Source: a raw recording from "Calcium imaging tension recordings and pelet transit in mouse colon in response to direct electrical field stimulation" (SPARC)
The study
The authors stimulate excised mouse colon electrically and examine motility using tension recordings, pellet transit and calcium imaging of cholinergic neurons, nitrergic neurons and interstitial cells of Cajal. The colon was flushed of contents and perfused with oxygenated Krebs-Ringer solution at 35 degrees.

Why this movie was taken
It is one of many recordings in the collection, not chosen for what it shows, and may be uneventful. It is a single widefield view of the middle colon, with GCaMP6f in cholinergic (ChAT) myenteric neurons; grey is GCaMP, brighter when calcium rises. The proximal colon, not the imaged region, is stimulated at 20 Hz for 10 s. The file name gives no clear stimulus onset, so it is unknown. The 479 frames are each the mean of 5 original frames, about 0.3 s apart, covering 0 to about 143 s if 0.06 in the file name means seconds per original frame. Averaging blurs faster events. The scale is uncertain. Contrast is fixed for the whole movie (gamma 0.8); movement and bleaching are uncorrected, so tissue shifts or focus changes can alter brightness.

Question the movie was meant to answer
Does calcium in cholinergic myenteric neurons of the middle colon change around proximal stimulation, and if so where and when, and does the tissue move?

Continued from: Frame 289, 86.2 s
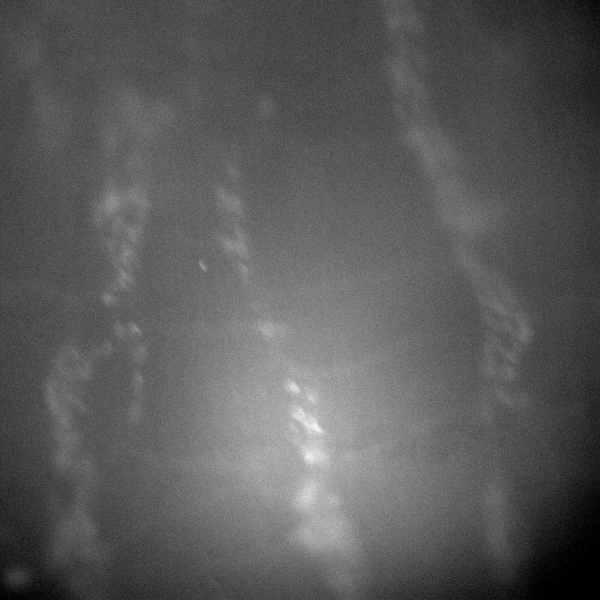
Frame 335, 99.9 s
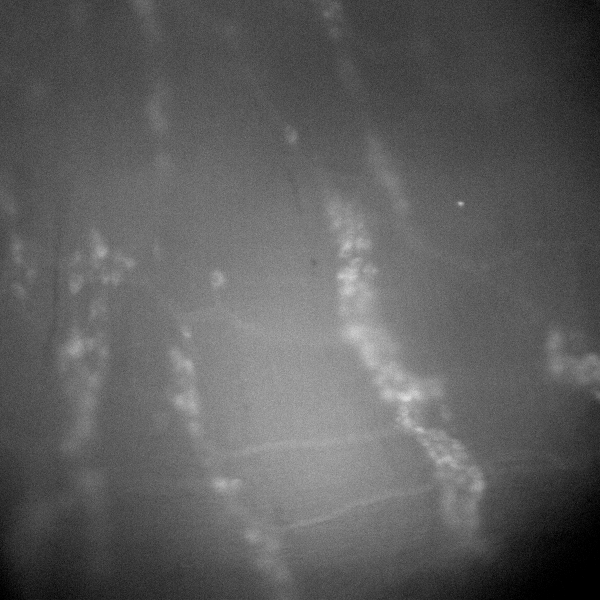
The muscle has nearly finished releasing the wall, while a sideways rocking takes over. The plexus keeps returning along the ganglion axis until 97.5 s, mostly in shortening steps, then slips slightly back by 99.9 s, so the lengthwise recoil is probably reaching balance. Meanwhile the ganglia drift left from 88.6 to 93.0 s, right until 97.5 s, then quickly left again. This back-and-forth continues as the lengthwise motion fades, further supporting two separate pulls. Rhythmic longitudinal contraction could produce it, but the ganglia keep nearly the same spacing, so the shortening is probably elsewhere.

As the wall untilts, the right-hand ganglion resolves into packed somata and nears the brightest illumination, while the formerly dazzling central neurons dim as they leave it. Two internodal strands stay visible from 90.6 s, unlike the transient lighting near 39.8 s, so better focus explains them more simply than axonal firing. Nothing here demonstrates another shared calcium rise, though modest firing in the right-hand ganglion cannot be excluded.

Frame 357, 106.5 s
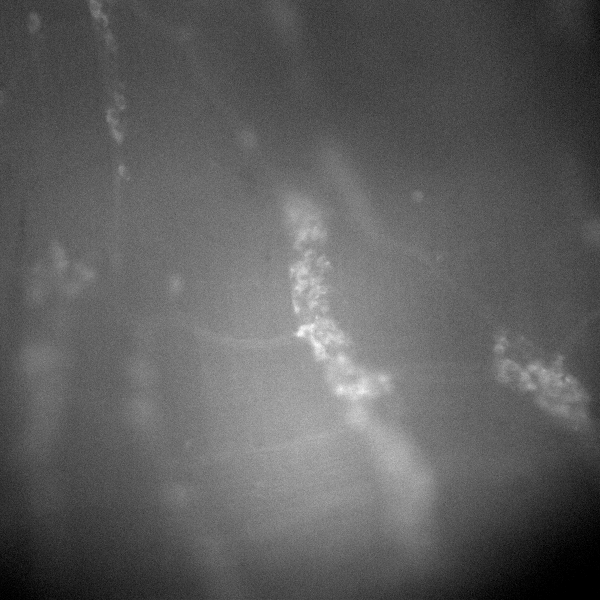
Individual cholinergic neurons are still firing late in the recording, while the wall comes to rest. Two neurons beside the top of the left ganglion brighten sharply by 101.1 s and remain bright at 102.0 s. They are drifting away from the best illumination and their neighbours change little, so spike bursts raising calcium fit better than movement. The ganglion then blurs, so calcium clearance cannot be timed. This resembles the early scattered firing rather than the shared response near 39.8 s.

The sideways pull continues left in shortening steps until the plexus barely moves by 105.3-106.5 s, with almost no lengthwise motion. The muscle pulls have probably reached balance, although muscle elsewhere may be holding this patch.

Between 102.0 and 103.2 s the wall also tilts or bends quickly: the right-hand ganglion's middle and a strand of somata at the upper left sharpen, while the left ganglia and the right-hand ganglion's lower end blur. Their brightness changes therefore need not be calcium.

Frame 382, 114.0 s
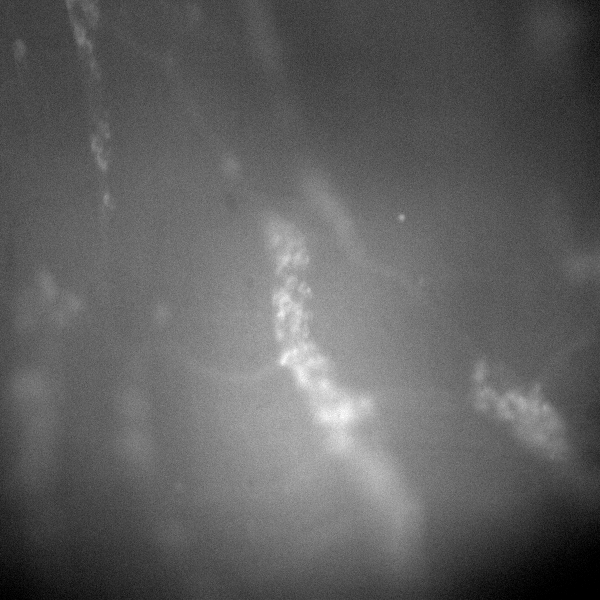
The wall's rest was brief: after a few seconds of slow leftward drift that stalls near 110.1 s, the plexus starts sliding along its ganglia in the release direction, clearly by 111.6 s and faster through 114.0 s. My suggestion that the muscle pulls had reached balance was therefore premature; remaining tone is probably still letting go, though muscle elsewhere could be dragging the patch. The ganglia keep nearly the same spacing, again arguing against strong local shortening.

As the slide gathers speed, the wall also moves in depth. Somata in the central and right-hand ganglia soften together and the lower internodal strands fade, while the small rounded spot between these ganglia sharpens, as one did during the second haul. A structure at another depth coming into focus fits better than a neuron firing.

The central ganglion's lower bulge brightens slightly, but so does the tissue around it, so calcium entry is unproven. No plexus-wide rise precedes this movement, unlike the first haul.

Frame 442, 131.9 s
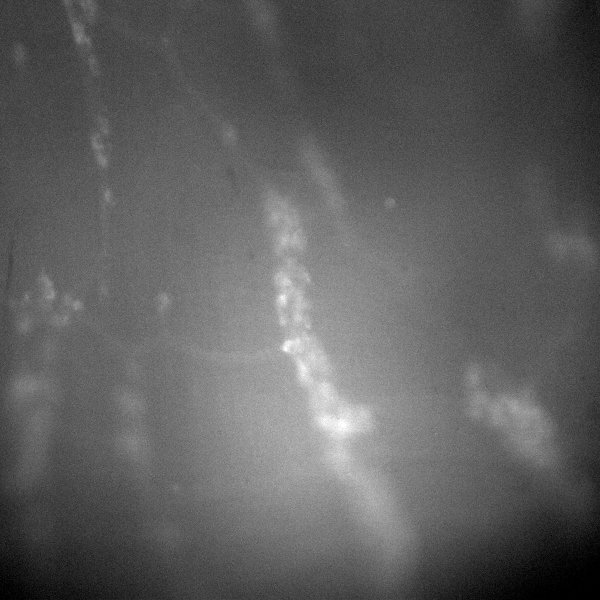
The wall is now deforming locally, with no shared calcium response. The slide in the release direction stops, and by 120.0 s the central ganglion has moved back in the haul direction; its lower bulge then returns until 128.9 s and nearly stalls. Meanwhile its upper end stays displaced, lengthening the stretch from that end to the bulge by roughly 15%. At 120 s the stretch from the upper strand's junction to the bulge was still about a third shorter than at the start of the recording, so this is partial recovery of a ganglion that had been compressed along its length. Relaxing circular muscle could allow this if the ganglia lie circumferentially, and longitudinal shortening might add the slight crosswise narrowing; pull from neighbouring wall or changing tilt could contribute. My earlier argument against strong local deformation no longer holds here.

Somata in several ganglia and internodal strands sharpen together within about a second near 121 s, with almost no lateral movement, then the central and right-hand ganglia soften by 131.9 s. So abrupt a change of depth could be the wall moving or the microscope being refocused; either explains the brightness better than firing. The small rounded spot sharpens and softens with them, weakening my inference that it lies at a clearly different depth. The bulge stays bright throughout, giving no sign of a discrete spike burst.

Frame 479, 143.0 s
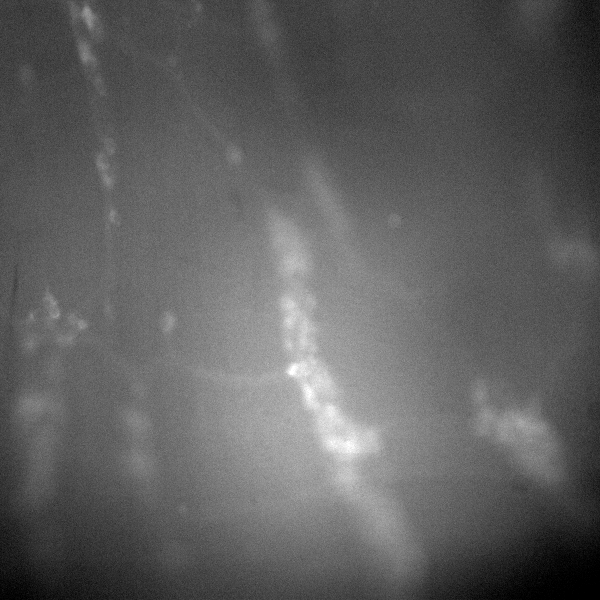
The muscle has little pull left, and the wall gives back a last short distance before the recording ends. The plexus is almost still lengthwise until 135.5 s, then creeps in the release direction; more than half of its two-soma-width travel comes in one quick step between about 140.5 and 142 s, after which it lies still. Residual tone probably lets go unevenly rather than draining steadily, though muscle elsewhere could have tugged this patch. The central ganglion keeps most of its lengthened form but remains about a quarter shorter than at the start, so that compression has not fully recovered. The right-hand ganglion travels less far than those on the left, so the patch shears or rotates slightly. A sideways wobble of less than one soma width over several seconds may be residual muscle rhythm, but its source is unseen.

No cholinergic neuron shows a convincing discrete calcium flash. The central ganglion's upper somata blur while those between the strand's junction and the bulge sharpen, which fits continuing tilt.

The activity from about 37 s to the haul at 51 s, first peaking near 40 s and then growing again in other cells, therefore remains the only clear shared calcium response. It preceded the large movements and began when responses begin in parallel recordings, so proximal stimulation is its likely trigger, though no marker in this recording confirms the onset.

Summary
Cholinergic myenteric neurons include motor neurons that contract muscle and interneurons that relay signals along the gut. From 0 to about 36 s, single neurons in at least four ganglia flashed at different times, some repeatedly, mostly for 1-3 s. This fits brief spike bursts without a travelling wave. From about 37 s, and mostly by 39.8 s, somata in every ganglion and the internodal strands brightened while the tissue lay nearly still, so shared firing is the best explanation. That response sagged by about 44 s, then a partly different set of cells, especially in the right-hand ganglion, grew brighter until 50.9 s.

At 51.2-51.5 s the plexus was hauled abruptly, smearing somata. Its lengthwise pull balanced near 53.8 s and reversed from 54.1 s. A second, longer haul ran from 56.8 to about 64 s, followed by staged release, mostly by 97.5 s, interrupted by short renewed pulls, then sideways rocking, slow drift and local deformation to 143.0 s. Two neurons flashed near 101 s. The muscle doing the pulling was never seen and may lie elsewhere.

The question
Probably yes. Calcium changed plexus-wide from about 37 s, in two overlapping phases peaking near 40 s and just before the haul; isolated neurons also flashed before 36 s and near 101 s. The right-hand and long ganglia tended to lead the left-hand ones by up to a second, but no clear wave was resolved.

The tissue clearly moved. An early slide peaked near 6 s, a small one began after 43 s, and large hauling began at 51.2 s and is obvious at 51.5 s. The reversal by 54.7 s and continued return at 86.2 s show its course. Motion and focus made calcium largely unreadable during the hauls. The dazzling neurons then probably had raised calcium, because contrast under the same illumination was less than half as great at 86 s, but cell identity and focus are uncertain.

This recording carries no stimulus mark. However, three other cholinergic recordings and one nitrergic recording of the set show a shared rise beginning at 36-38 s and movement beginning or building from about 50 s. A common stimulus starting near 36-37 s is therefore much likelier than spontaneous activity. The hauling would then follow soon after the 10 s train, as reported for proximal stimulation (PMC11937701). All times depend on the assumed 0.06 s per original frame.

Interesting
1. Firing came in two phases before the haul, about 14 and 6 s ahead of it, with different cells favoured. The first may be locked to the stimulus and the second may belong to the approaching contraction; in other colons, many neurons that usually fire only during contraction fire before it when movement follows the end of proximal stimulation (PMC11937701). I am confident of the two phases, less of their causes. Recording the stimulus pulse and tension together, with trains of different length, would test this.

2. Lengthwise and crosswise pulls changed independently at 53.6-54.1 s and 93-99.9 s. Circular and longitudinal muscle may be driven separately. I am moderately sure of the motions, not their sources. Imaging muscle calcium, or mapping strain across a wider field with marked gut axes, would help.

3. Along the long ganglion, matching landmarks lay about a third closer at 100-120 s than before the response, and still about a quarter closer at 143.0 s. The late lengthening therefore did not restore the starting geometry. Residual muscle tone is possible. I am moderately sure of the change, but tilt could contribute. Depth-resolved imaging before and after relaxing the muscle would separate them, although dihydropyridines such as nifedipine also quiet these neurons (PMC11937701).

